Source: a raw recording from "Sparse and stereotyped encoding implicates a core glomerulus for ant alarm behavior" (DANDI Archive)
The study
The authors use two-photon calcium imaging in living clonal raider ants (Ooceraea biroi) to ask how alarm pheromones are represented across antennal lobe glomeruli, and how alike this is between individuals. Ants received alarm pheromones, general odorants or paraffin oil (negative control).

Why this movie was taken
It is one of many recordings, from the general odorant experiment. A 60-day-old adult worker expresses GCaMP6s in olfactory sensory neurons (ObirOrco-QF2, 15xQUAS-GCaMP6s; also ie1-DsRed); their axons end in the glomeruli, which brighten as calcium rises. The right antennal lobe is shown; up is lateral, right is anterior, though the picture may be rotated or mirrored. Propionic acid (48%) is given from 2.3 to 7.3 s. Left panel: fluorescence, dim planes brightened. Right panel: largest dF/F among planes against the first two volumes, black 0% or less to white +168%; falls are not shown, and movement or depth drift can cause speckle, patches or bright edges. Maximum projection of 8 planes, 15 µm apart, 35-140 µm deep, so depth is lost. 40 volumes, about 1.2 s apart, 0 to 47.18 s; 0.385 µm per pixel. Sideways movement was cancelled; bleaching was not corrected.

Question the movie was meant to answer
Does fluorescence in the antennal lobe change around the propionic acid stimulus, and if so where, when and for how long?

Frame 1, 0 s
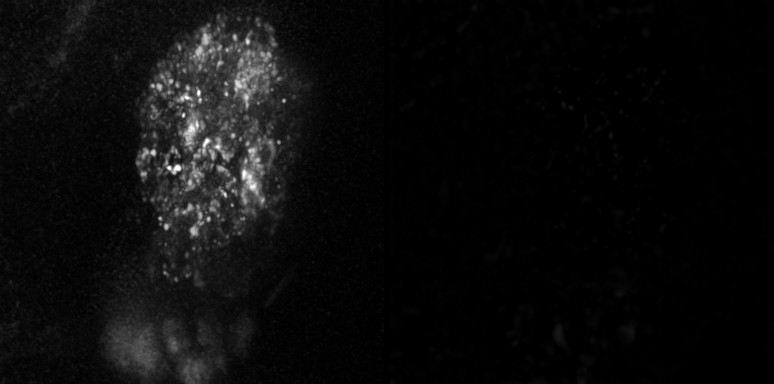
The antennal lobe is at rest before the odour arrives, its olfactory sensory axons showing only baseline GCaMP6s fluorescence. These neurons have their cell bodies in the antenna. Each normally expresses one odorant receptor together with the co-receptor Orco, and axons sharing a receptor converge on a glomerulus, where they synapse onto projection neurons and local interneurons. Clonal raider ants have about 500 glomeruli, so odour identity can be carried by which few become active. When receptor channels open, spikes invade the terminals, calcium enters, and GCaMP6s brightens, reporting the lobe's sensory input rather than its output.

Here the terminals fill an oval, densely granular neuropil, with glomeruli from different depths overlaid. The uneven brightness probably reflects indicator level and axon density as well as resting calcium, so bright spots need not be active. Smoother, rounded bodies lie beyond the medial end; they may be large or out-of-focus glomeruli, but their identity is uncertain.

The dF/F map is almost empty, as it must be when this volume helps define baseline; the faint flecks are probably noise or slight movement. Propionic acid comes at 2.3 s. In flies, acids are detected largely by ionotropic receptors without Orco, so the response in these Orco-expressing axons could be sparse.

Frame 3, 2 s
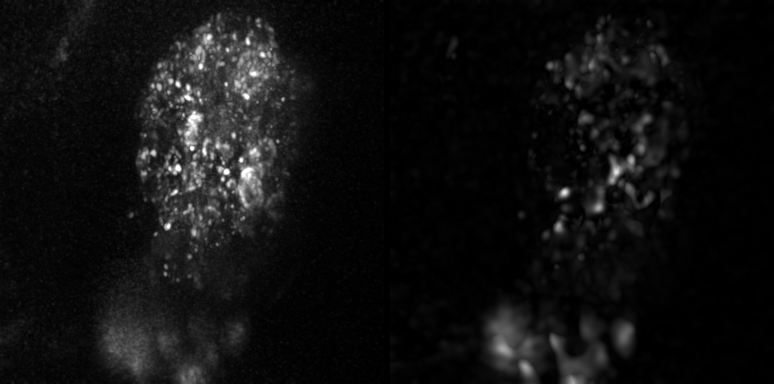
The lobe appears to shift in depth just as propionic acid starts, so a sensory response cannot yet be separated from movement. This volume began at about 2.4 s, right after odour onset, and the dF/F map changes abruptly, having stayed nearly empty through the volume before. Increases appear as spots and crescents scattered through the medial half of the neuropil, more weakly laterally, and in the rounded bodies beyond its medial end.

Calcium entering axon terminals should brighten glomeruli in place. Instead, the fluorescence is rearranged: different granules are bright, some medial bodies brighten while neighbours dim, and a thin streak outside the neuropil almost disappears. This suggests the brain moved along the imaging axis, perhaps because the ant reacted to the odour or air pulse with muscle contraction. Some glomeruli may also be responding, since GCaMP6s can rise within a second: fluorescence along the anterior margin, including a large elongated glomerulus near its medial part, is about 10-15% above rest, against about 5% for the whole lobe. A true response should follow the odour; a footprint that merely persists could equally be a held depth offset.

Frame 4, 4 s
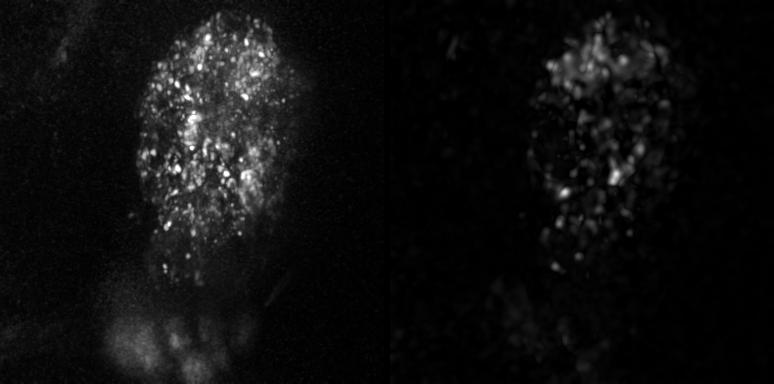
The medial tissue returns to its starting depth, but the neuropil does not: it stays displaced and moves further the same way, and a cluster of increases emerges in the lateral part of the antennal lobe. The rounded medial bodies lose almost all of their dF/F increase and the thin streak outside the neuropil reappears. The bodies' earlier rise was therefore mostly displacement, since a calcium signal in so many of them would be unlikely to vanish within about a second while propionic acid is still flowing.

Meanwhile, the lateral glomeruli brighten from scattered, weak patches into a more continuous cluster. Calcium building up in Orco-expressing terminals could do this, but a similar cluster appears in a paraffin oil recording from the same ant when its neuropil shifts, so depth change is the likelier cause. Two compact spots farther medially keep roughly their place and strength, while crescents beside them fade and small new spots appear near the medial edge.

The anterior margin falls back almost to its resting level together with the medial bodies, so its rise at 2 s was probably linked to their displacement.

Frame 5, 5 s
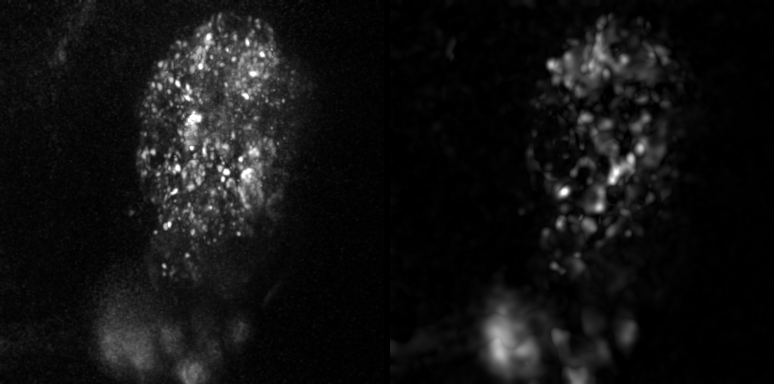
The neuropil completes its depth shift and the medial tissue jumps again while propionic acid is still flowing, so the lateral signal grows with displacement rather than surviving it. The rounded medial bodies regain a strong dF/F increase within about a second, yet in raw fluorescence the largest spreads without a brighter peak and its neighbours are rearranged, some brighter and some dimmer. Movement explains this better than calcium, perhaps through renewed muscle contraction. The thin streak stays visible this time, so the medial tissue probably does not move as one rigid block.

The lateral glomeruli keep the same footprint and strengthen by about a fifth. Sustained calcium entry into sensory terminals remains possible, but the granules around them are still being rearranged toward one fixed pattern.

The two compact spots farther medially also strengthen, by about half, and new patches and partial rings appear between and around them in the same volume, as a new section through the glomeruli would produce. The anterior margin rises again to about 7% above rest. Because it dipped at 4 s with the medial bodies and recovers with them, odour-driven calcium there cannot be separated from movement.

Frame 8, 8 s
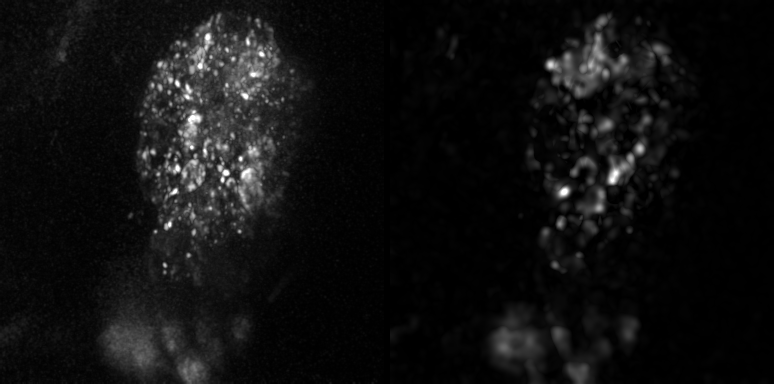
The neuropil is now held in its displaced position, and the lateral glomeruli keep their signal through the rest of the propionic acid pulse and into the first volume after it ends, at about 8.5 s; only the medial tissue moves back toward its starting depth. The rounded medial bodies keep a strong dF/F increase until about 7.3 s, then lose much of it within one volume. Patches on the anterior side and near the medial edge of the neuropil weaken with them. The anterior margin, about 5% above rest at 6 to 7 s, is back at its resting level, so much of that signal was probably displacement, though falling calcium after odour offset would look similar.

The lateral cluster keeps its footprint and dims only slightly. Its outlasting the odour does not identify it as a sensory response: GCaMP6s releases calcium slowly and odour may linger, but a neuropil that has not moved back would show the same fixed pattern. The two compact spots and the crescent between them persist in the same way, which fits a shared depth offset better than independent activity in several glomeruli.

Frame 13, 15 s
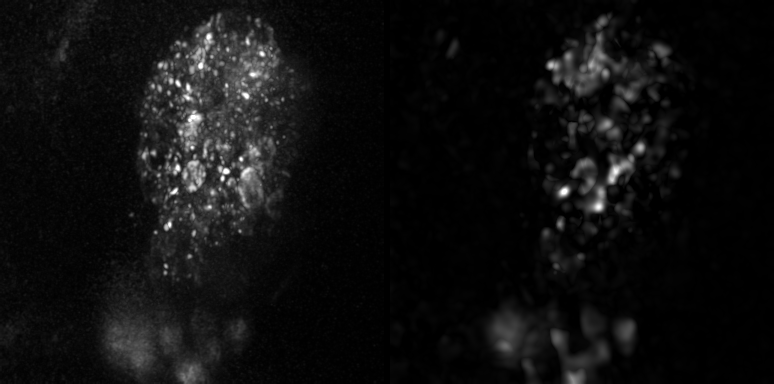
The sensory axons show no clear recovery after propionic acid ends: more than 7 s after odour offset, the lateral glomeruli keep almost the same dF/F footprint, dimmer by about 15%. Lingering odour or prolonged firing could keep calcium high, but GCaMP6s alone would usually fade noticeably over this time. A lasting change in depth, placing different axon terminals in the imaged planes, gives such a fixed pattern more simply, and the arrangement of granules has indeed not changed since the odour.

The medial tissue has not settled. The rounded medial bodies change from volume to volume: at about 12 s the largest brightens while its smaller neighbours nearly vanish, then the smaller ones return as the thin streak fades. Such reversals suggest ongoing movement, probably from muscle or haemolymph pulsation.

Within the neuropil, the two compact spots persist, and the crescent between them fills out. The glomerulus-like profile there gains about 10% in raw fluorescence while the lobe as a whole loses about 4%, so it does not simply share the general fading. Slow calcium entry is possible, as is a gradual local change in section; neither follows the odour's timing.

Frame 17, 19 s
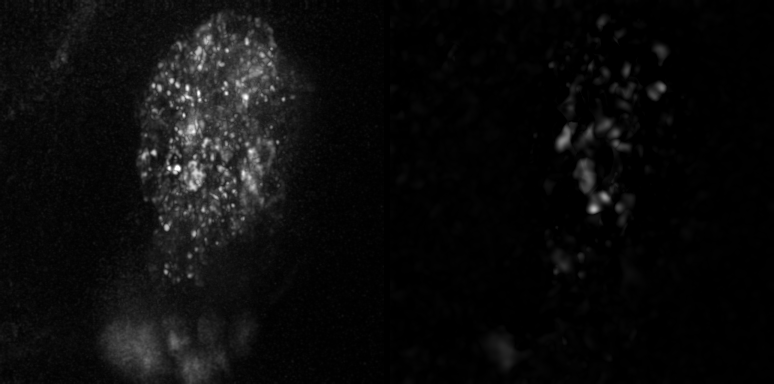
The brain snaps back toward its starting depth between about 18 and 19 s, and most of the lateral signal goes with it. The lateral glomeruli hold a nearly fixed dF/F footprint until then, with no gradual decline, and lose almost all of it within one volume. Calcium clearance and GCaMP6s unbinding would probably be slower and would dim glomeruli in place, but here the granules rearrange and the medial bodies lose their increase too. A bright pair of granules in the medial half has almost no dF/F, as expected if baseline structures are back in the imaged planes.

The lateral cluster's long persistence was therefore mostly a held depth offset; a smaller or earlier odour response could still be hidden within it.

Both compact medial spots vanish in the same volume, so they too belonged to the displaced position rather than marking two active glomeruli. The former crescent remains as a weaker, fuller oval, brighter in raw fluorescence than before the odour, and new patches appear. These could be slow activity, but imperfect realignment is equally plausible.

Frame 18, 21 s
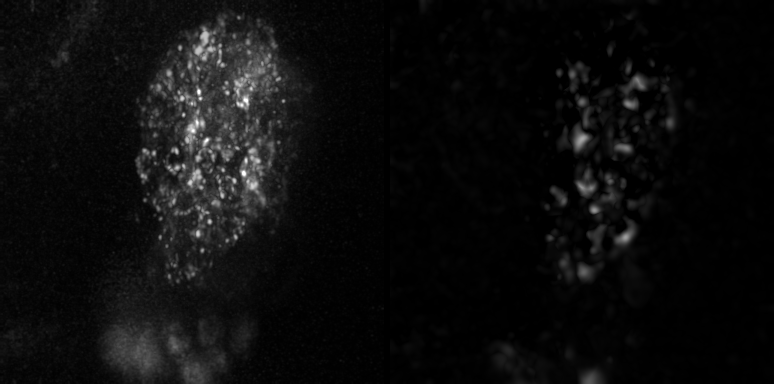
The brain shifts in depth again, apparently past its starting depth and away from the position it held earlier, more than 13 s after propionic acid ended. This new dF/F pattern is therefore poor evidence for an odour response. Within one volume the bright pair of granules in the medial half disappears and dark-centred, ring-like profiles stand out there, while the smaller medial bodies show sharper outlines. Different sections through the glomeruli, rather than the same terminals gaining calcium, would explain this.

The dF/F increases spread across the neuropil as wedges, partial rings and an anterior-edge band, and the former crescent shrinks from an oval to a V. Several patches present at 19 s vanish while others appear beside them, as displacement would produce. The lateral tip stays nearly empty, so the earlier held pattern has not returned.

One compact medial spot keeps its place but dims in the same step, so it too probably follows depth. Spontaneous muscle contraction is probably moving the brain, though its cause is not visible.

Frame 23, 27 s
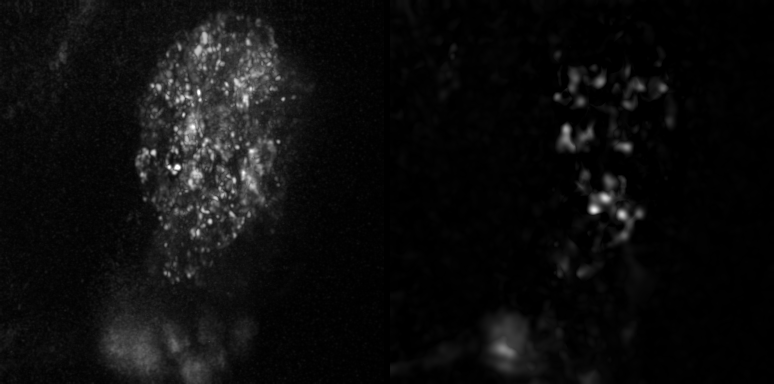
The brain jumps toward a new resting depth between about 23 and 24 s, more than 16 s after propionic acid ended, and then holds nearly still. The bright pair of medial granules returns within one volume, while the wedges and anterior-edge band fade, so structures closer to the baseline set are probably back in the imaged planes.

Alignment is not complete: a cluster of compact spots stands out in the anteromedial neuropil at the same step and barely changes through 27 s. One of them was visible at 21 s, nearly vanished at 22-23 s, then returned brighter, following the displacement more than a calcium time course. A small patch near mid-lobe keeps its place throughout and could be slow activity, but nothing links it to the odour.

At 27 s the largest medial body gains dF/F while the neuropil stays unchanged. Since planes are scanned in turn, a brief twitch could affect only its depth; local tissue movement is also possible.

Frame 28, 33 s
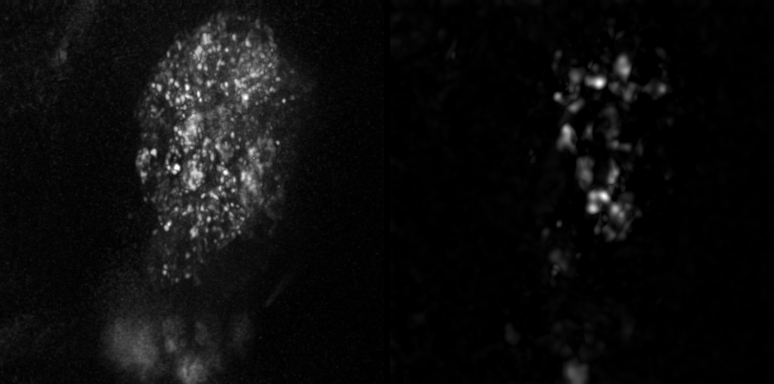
The brain now drifts slowly rather than jumping, and the sensory axons show no clear new response more than 20 s after propionic acid ended. The anteromedial cluster keeps most of its dF/F footprint, but one bright spot weakens as neighbouring ones merge and fill out. Just lateral to it, a faint patch grows over about 5 s into an oval, and two patches near the lateral end also strengthen gradually. Slow spontaneous calcium entry could do this, but other increases change shape or fade meanwhile, so gradual depth drift is the simpler explanation.

By 33 s a second patch has brightened beside the oval and the thin streak near the medial bodies has reappeared, suggesting a further small shift rather than recruitment of glomeruli.

The largest medial body loses its 27 s increase within one volume, partly regains it at 29 s, then loses it again while the neuropil changes little. That flicker suggests brief or local movement, perhaps muscle or haemolymph pulsation, rather than sensory calcium.

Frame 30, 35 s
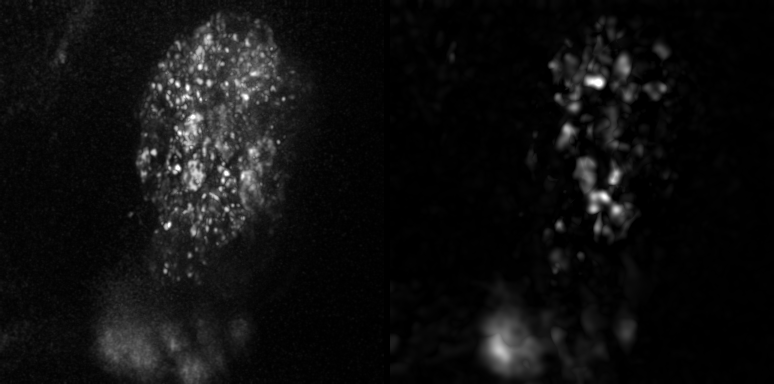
The brain shifts again about 27 s after propionic acid ended, and the medial tissue moves more than the neuropil. The rounded medial bodies change in sequence: by 34 s several smaller ones gain dF/F as the thin streak beside them disappears. By 35 s the largest body rises strongly, while the one at the medial edge of the view, raised since 33 s, loses its increase. In raw fluorescence the largest body mainly spreads and changes outline rather than simply brightening in place. Opposite changes in neighbours fit tissue sliding through the imaged planes better than shared calcium entry, probably driven by muscle or haemolymph movement.

The sensory axon terminals follow by a smaller step: the anteromedial cluster and its neighbouring oval keep their footprints, but patches reappear around the lateral tip and small spots sharpen medially. The lateral patches begin to refill the footprint held from about 4 to 18 s, although no odour has been given since. That return with a depth shift argues against a late odour response and supports displacement as the source of the earlier lateral pattern, though slow activity in the persistent spots remains possible.

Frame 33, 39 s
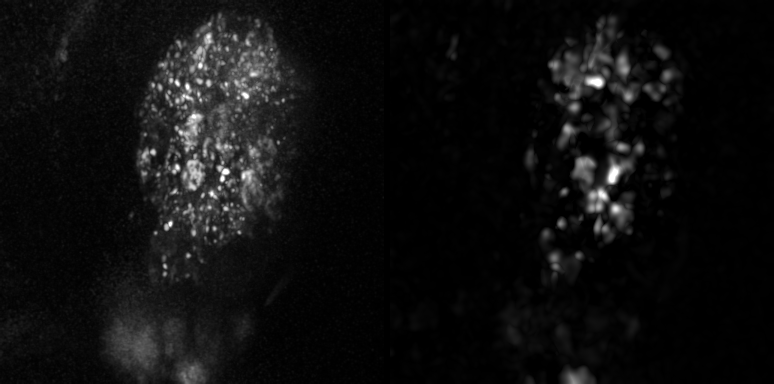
The medial tissue rocks back and forth through the imaged planes, and by 39 s a small shift reaches the neuropil, more than 31 s after propionic acid ended. The largest medial body loses most of its dF/F by 36 s, partly regains it at 38 s, then loses nearly all of it. The thin streak beside it does the opposite, sharpening, fading and sharpening again. That reciprocal pattern fits repeated displacement, perhaps muscular, better than calcium.

The sensory terminals hold their footprint until 38 s. At 39 s one anteromedial spot brightens, along with granules at the same place in raw fluorescence. Spontaneous calcium entry is possible there, but in the same volume its neighbouring cluster splits into four spots and new patches appear at the neuropil's medial edge, so a new section through the glomeruli is likelier.

Lateral patches fill in more gradually, and by now reproduce much of the footprint held from about 4 to 18 s. Since no odour is present, slow drift back toward that earlier depth explains this better than renewed sensory activity.

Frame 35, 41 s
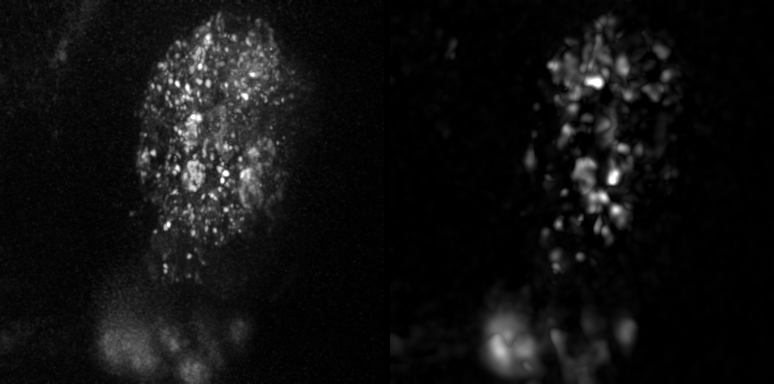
The medial tissue jumps through the imaged planes again between about 40 and 41 s, more than 32 s after propionic acid ended, while the sensory neuropil shifts only slightly. The largest medial body and several smaller neighbours gain strong dF/F within one volume, as the thin streak nearly disappears and the body at the edge of the view, which had already lost about half its increase by 40 s, stays weak. In raw fluorescence the largest body spreads and its neighbours change outline, so this repeats the 35 s displacement, probably muscular, rather than showing calcium entry.

The axon terminals mostly keep their footprint. The anteromedial spot that brightened at 39 s stays bright for three volumes, becoming more compact, so it was not a single-volume twitch; slow spontaneous activity or a held depth offset could both explain it. Its four-spot neighbour partly merges, and a faint patch at the medial edge vanishes, pointing to slight residual movement. Nothing here indicates a late odour response.

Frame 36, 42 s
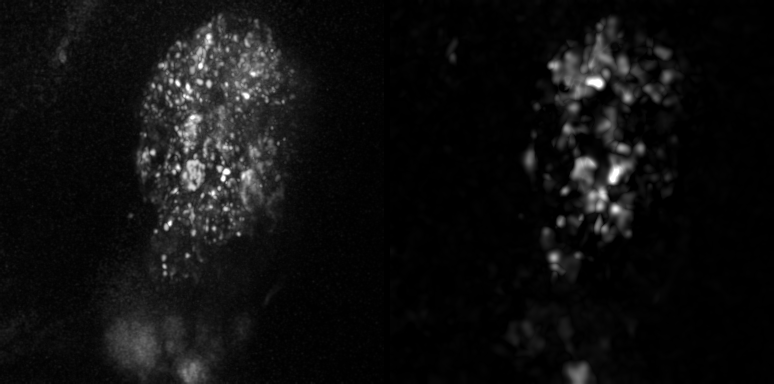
The medial tissue slides back through the imaged planes within one volume, about 35 s after propionic acid ended, and the sensory neuropil follows slightly. The largest medial body and its smaller neighbours lose almost all their dF/F, while the thin streak returns and the body at the edge of the view regains its increase. This reverses the 41 s jump too abruptly and too exactly to be calcium clearance, and muscle contraction and relaxation remain the likely cause.

The axon terminals return toward their 39 s pattern: the anteromedial cluster separates into four spots again, and a faint patch reappears at the neuropil's medial edge beside a brightening spot. Because these details come and go with the medial tissue, they probably reflect depth rather than glomerular activity.

The brightest anteromedial spot stays strong in both positions, so slow spontaneous activity remains possible there, although it now fans out laterally. Nothing ties it to the odour.

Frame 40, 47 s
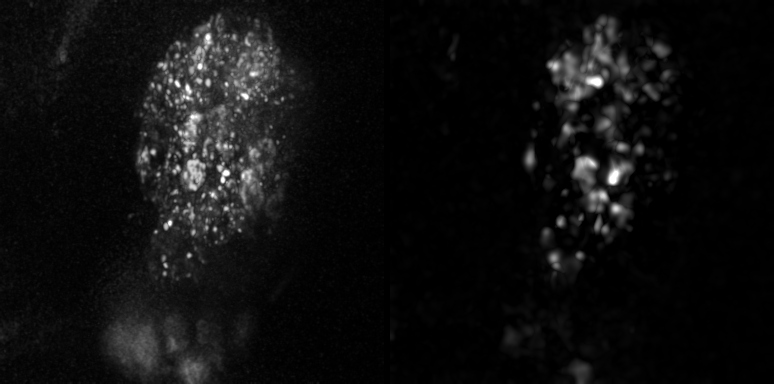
The sensory axons end the recording in a nearly fixed pattern, about 40 s after propionic acid stopped, while the medial tissue still moves with decreasing amplitude. The largest medial body gains dF/F at 44 s, loses most of it within one volume, rises weakly at 46 s and fades again. The thin streak is sharp during that weak rise, so the two are not strictly reciprocal; the tissue probably deforms locally as well as shifting in depth.

The anteromedial spots and lateral patches barely change through these twitches, apart from a faint patch at the neuropil's medial edge that dips at 44 s and returns. Such stability fits a held depth offset, and the lateral footprint now closely resembles the one held from about 4 to 18 s, although the odour is long gone. Slow calcium elevation remains possible in single spots.

Overall, fluorescence changed from odour onset, but repeated displacement explains most of it. Paraffin oil alone, given to the same ant in another recording, produced a very similar lateral pattern when the neuropil shifted, so that pattern is not specific to propionic acid. A small odour response may still be hidden in the early changes; this trial cannot establish it or rule it out.

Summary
Olfactory sensory neurons carry odour signals from the antenna to the antennal lobe, where axons sharing a receptor converge on a glomerulus. Calcium entering their terminals should brighten GCaMP6s in place.

The lobe was at baseline before propionic acid. From about 2.4 s the neuropil shifted in depth, reaching by 5 s a position it then held; from 4 s lateral glomeruli formed a brighter cluster. That pattern outlasted the odour (7.3 s), dimmed by about 15% by 15 s, then vanished within one volume between 18 and 19 s as the brain moved back, too abruptly for calcium clearance. At 21 s the neuropil moved past its starting depth, near 24 s it jumped back, and from then to about 42 s it drifted toward the earlier held position while the medial bodies twitched repeatedly.

As it drifted, the lateral pattern returned without odour. The same ant given paraffin oil alone showed a very similar pattern, starting near 6 s, holding until about 28 s and returning later. Displacement therefore explains most of what changed.

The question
Fluorescence does change at odour onset: dF/F is nearly empty at 0 s, then rises from 2.4 s across the medial half and, from 4 s, most coherently in the lateral part. The lateral pattern lasts until about 18 s, returns from about 35 s, and other patches continue to 47 s.

The lateral pattern is probably not a sensory response, because paraffin oil reproduces it, it collapses in a single volume, and it recurs long after the odour. The best remaining candidate is the anterior margin, including a large elongated glomerulus: about 5-15% above rest in most volumes of the pulse and back to rest by 8.5 s. A second propionic acid trial in this ant shows a stronger rise there during the odour, and the paraffin trial does not. But here it dips at 4 s with the medial bodies, and in the second trial it rises again long after the odour, so movement could cause it. Propionic acid does activate Orco-labelled glomeruli in other clonal raider ants (PMC11265976), so a small response is plausible but not shown.

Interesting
1. The brain moves between several positions: its starting depth, the one held from 5 to 18 s, and another at 21 to 23 s on the other side of the start. The first shift coincides with odour onset in both propionic acid trials but comes nearly 4 s after onset with paraffin oil. It may be a reaction to odour or airflow, or chance. I am fairly sure of the movement, not its cause. Filming the body over many odour and air-only trials would test this.

2. A mid-lobe glomerulus-like profile grows from a crescent at 8 s to a filled oval at 39 and 47 s, and its raw fluorescence climbs during the 5 to 18 s hold while the lobe as a whole fades. With paraffin oil it steps with the displacement and then stays flat. Slow calcium entry and a creeping change of section are both possible. Finer depth sampling with a calcium-independent marker in the same axons would separate these.

3. The medial bodies often move while the neuropil stays nearly still, as at 4 s, when they return and it does not. The tissue probably deforms locally. I am moderately sure, because planes are scanned in turn and brief twitches may affect only some. Faster volumes, with heartbeat and muscle recordings, could identify the driver; anatomical staining could identify the bodies.

